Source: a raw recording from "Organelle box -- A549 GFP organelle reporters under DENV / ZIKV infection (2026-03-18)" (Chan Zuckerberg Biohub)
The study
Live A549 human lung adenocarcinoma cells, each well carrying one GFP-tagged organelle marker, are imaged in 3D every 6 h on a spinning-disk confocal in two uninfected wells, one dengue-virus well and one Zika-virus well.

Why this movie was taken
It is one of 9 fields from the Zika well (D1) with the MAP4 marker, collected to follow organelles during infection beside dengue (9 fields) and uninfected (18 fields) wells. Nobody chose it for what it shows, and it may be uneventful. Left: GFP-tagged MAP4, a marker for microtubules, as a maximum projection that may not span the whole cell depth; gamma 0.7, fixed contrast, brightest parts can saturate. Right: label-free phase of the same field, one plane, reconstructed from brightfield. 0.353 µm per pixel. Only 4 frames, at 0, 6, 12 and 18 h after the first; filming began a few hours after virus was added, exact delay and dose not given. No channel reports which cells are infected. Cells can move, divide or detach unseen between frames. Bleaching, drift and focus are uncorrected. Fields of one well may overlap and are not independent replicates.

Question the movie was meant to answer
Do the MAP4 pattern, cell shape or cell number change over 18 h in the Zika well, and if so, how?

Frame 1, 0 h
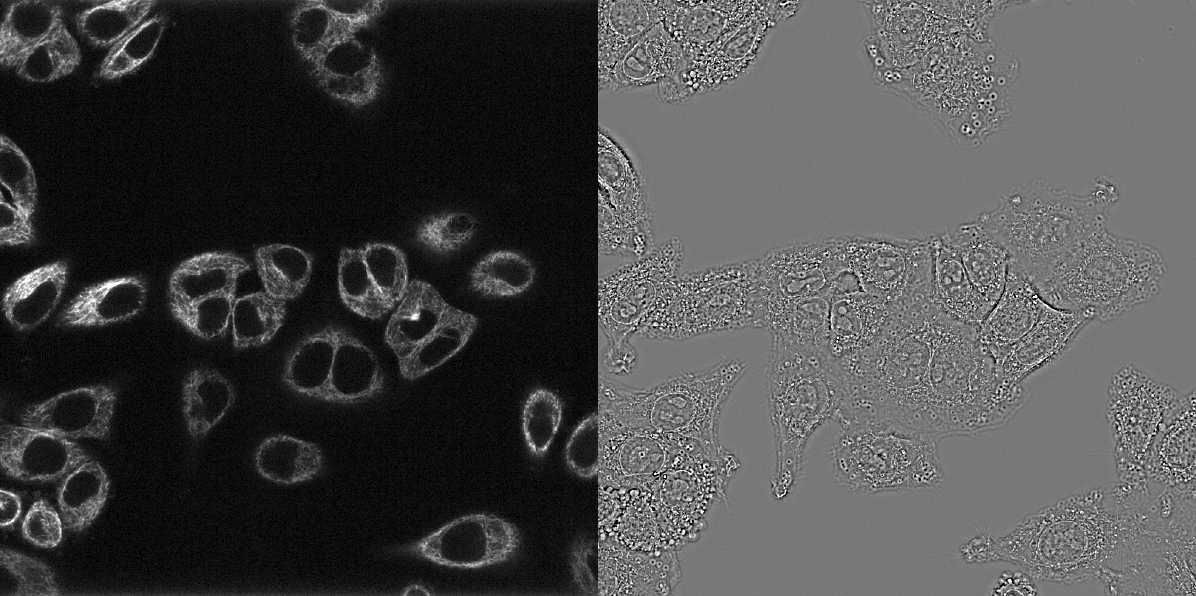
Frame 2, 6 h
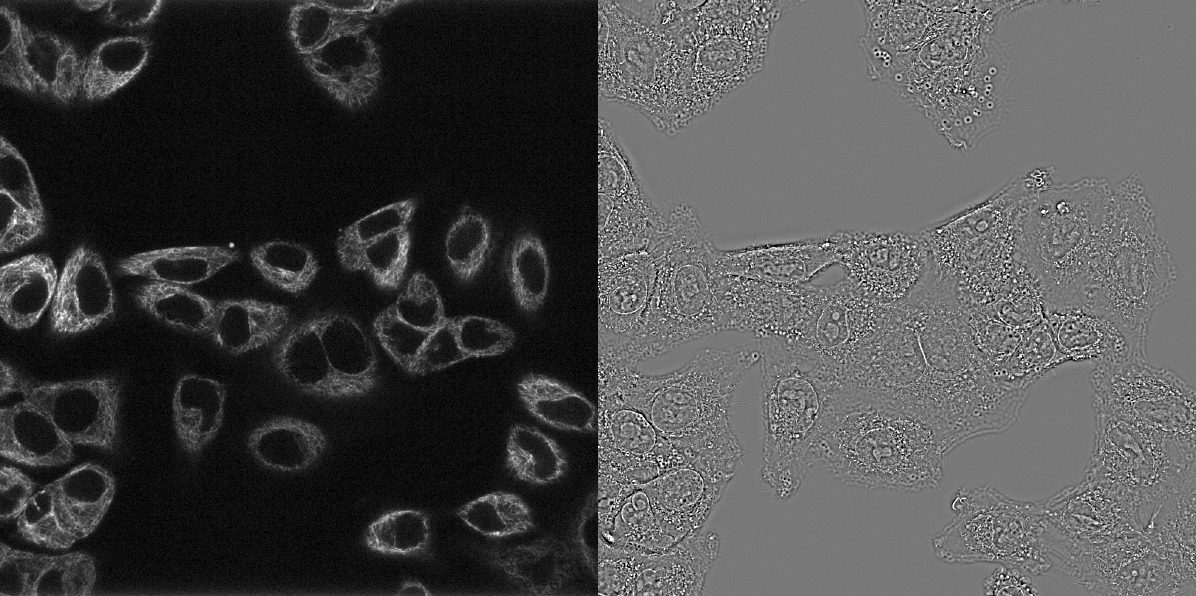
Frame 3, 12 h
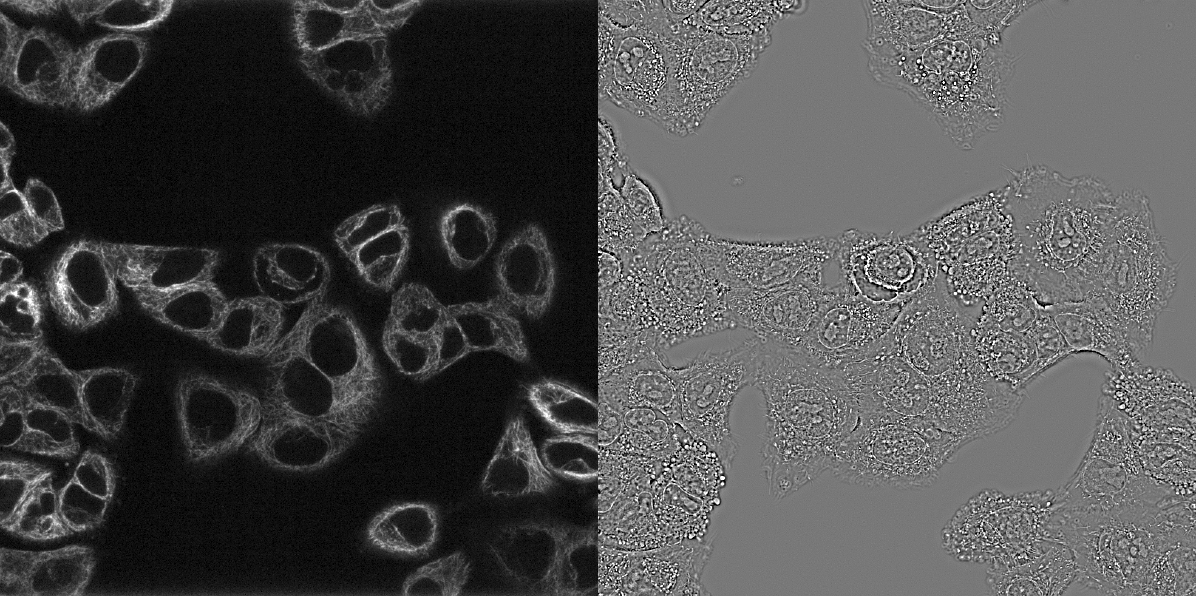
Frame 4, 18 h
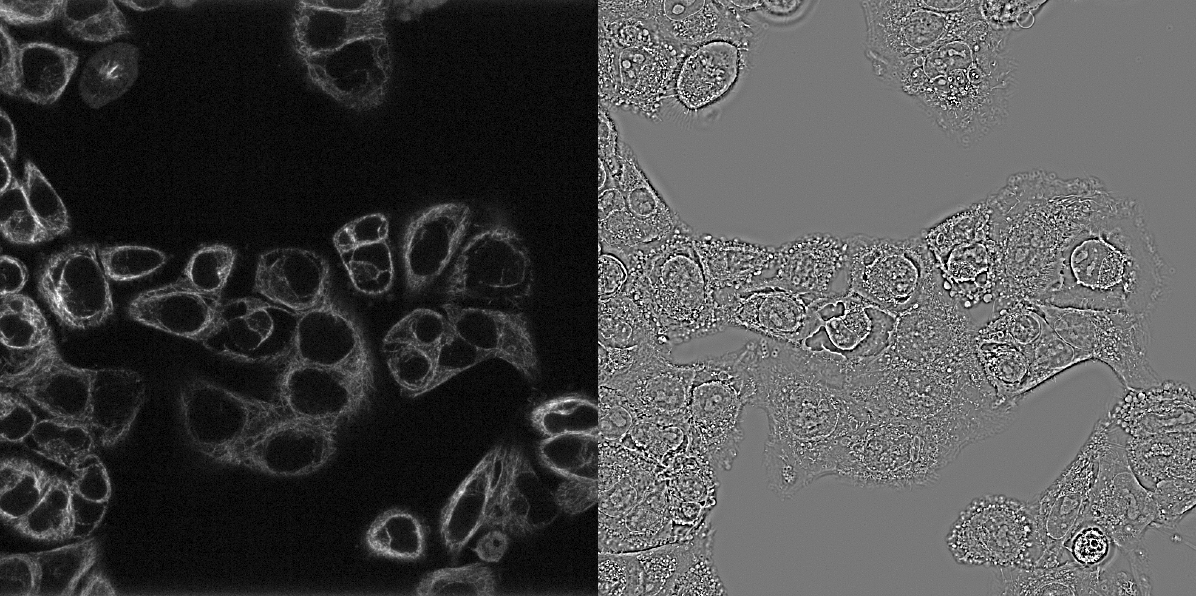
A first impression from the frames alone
The MAP4 gap closes within 6 h while a bold phase ring remains around the nucleus. Seen: the crescent obvious at 12 h is replaced by a continuous mesh at 18 h in a cell at the same place, yet phase still shows a sharp ring around the nucleus. Inference: the compartment may collapse or empty, or microtubules may regrow over it, so the state could be reversible rather than a one-way path to death. The mismatch suggests that the optical boundary is not simply the edge of the microtubule network. Because intervals are 6 h, cell identity rests on position.

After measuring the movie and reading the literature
One cell's large microtubule-free pocket mostly closes
In one cell of a Zika-exposed well, a large microtubule-free crescent seen at 12 h was mostly filled by granular cytoplasm with microtubules at 18 h, leaving small pockets where the bold optical outline remains.

What is missing comes first. This is one cell, with 6 h between frames and no z-slices, membrane, ER or infection marker. The cause, the vacuole's origin, the way it shrank and the cell's fate are untested.

A cell on the upper free edge of the island has an ordinary microtubule mesh at 6 h. At 12 h it holds a MAP4-free crescent around the nucleus and its adjoining cytoplasm, smooth in phase and edged by bold lines. At 18 h mesh is back.

The closure is real, in 1 of 1 unmistakable 12 h crescent in this field. The crescent measured 93.8 um2; 18 h pockets total about 14 um2, or 23 um2 with a slit beside the nucleus. Inside the former lumen MAP4 rose from background (6.5) to 21.4, and fine phase texture from 25.5 to 48.3, near its 6 h level. ZIKV_7 is an overlapping field with the same cell and gives the same result; it is not a biological replicate. Cell area and summed MAP4 in the main movie hardly changed.

The second half needs correcting. The 18 h phase line is a set of arcs, not a ring round the nucleus. The strongest lies on a MAP4-poor slit and an outlined pocket is MAP4-dark, but the lower arc is only suggestive and a third spot is not significant. Remnants of the compartment explain most, not certainly all, of the supposed mismatch.

The best reading is collapse or emptying of a large fluid vacuole. A swap with the neighbour that has a crescent at 18 h needs moves of about 30 um each, against 4.1 and 2.7 um without it. A projection could hide a gap under filaments, but the single phase plane also turned granular; slices would settle it. Display scaling and excerpting do not explain a change that both channels and both fields show.

Bold-edged dark regions occur at 18 h in all three Zika-well fields (4 of 39, 8 of 38, 1 of 53) and in 0 of 469 regions across two uninfected and one dengue field. Two Zika fields overlap, the cut-off was chosen after seeing the crescent, and the count is insensitive, so this is only a hint. It also shows more such regions at 18 h than at 12 h: the field trend is growth, against general reversal. ZIKV_6 gave no second closure.

Zika vacuolization is established; the nearest opened account is the review PMC6971992, which describes vacuoles ending in death. Transient vacuoles are known for BK polyomavirus. The main Zika paper could not be opened. One closure with microtubule refilling is what is left as new.

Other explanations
1) A different cell at the site (about 7%): a neighbour about 25 um away has a crescent at 18 h. Against: a swap needs moves of about 30 um each, against 4.1 and 2.7 um without it. For: one upper-left neighbour's pairing is uncertain (nuclear dark area 124 to 63 um2, perhaps a division). 2) Gap persists but is hidden by filaments above or below in the projection (about 12%): the single phase plane turning granular argues against it; slices not available, focus uncorrected. 3) Microtubules regrowing over an unchanged compartment (about 4%): the outer phase outline and smooth lumen are gone; but two arcs without clear MAP4 loss leave a small local mismatch possible. 4) Cell-in-cell and release (about 2%): one nucleus visible and inner cytoplasm joins the rim. 5) Drift, bleaching or splice: rejected by the overlapping field and stable summed MAP4.

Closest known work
Nearest opened: PMC6971992 (passages), a review citing Monel 2017: time-lapse and electron microscopy of Zika-infected cells showed extensive ER-derived vacuoles ending in paraptosis-like death. Same: large vacuoles after Zika exposure. Differs: no closure or microtubule refilling in the passages read. PMC5470047 (Monel 2017 itself; tried, not in the open collection): prior report of collapse there cannot be excluded. PMC11581322 (opened, passages): vacuoles in BK polyomavirus-infected kidney cells are transient, most gone before 36 h in time-lapse without apparent harm; differs: other virus, endo-/lysosomal vacuoles. PMC7508361 (opened, passages): Zika vacuolization in human myoblasts. PMC9555206 (opened, passages): Zika vacuoles in neural progenitors, more at 72 h. PMC13288479 (opened, passages): Zika and West Nile in A549 form a microtubule cage round nucleus and replication vesicles; no empty vacuole. Left as new: a single instance of closure with MAP4 refilling.

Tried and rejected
Whole-frame phase-panel drift estimate, inconsistent shifts of about 20 px, not used. Rectangular crescent box mixed rim and lumen, replaced by an eroded lumen mask; first run of that mask failed by selecting background. Count of bold phase patches scored 0 in main at 12 h, failing its positive control. Bold-rim count at cut-off 38 also missed the crescent (score 34); at 33 it finds it in main at MAP4 threshold 11 only and in ZIKV_7 at 14 only. General decoupling of the optical boundary from microtubules: not supported.

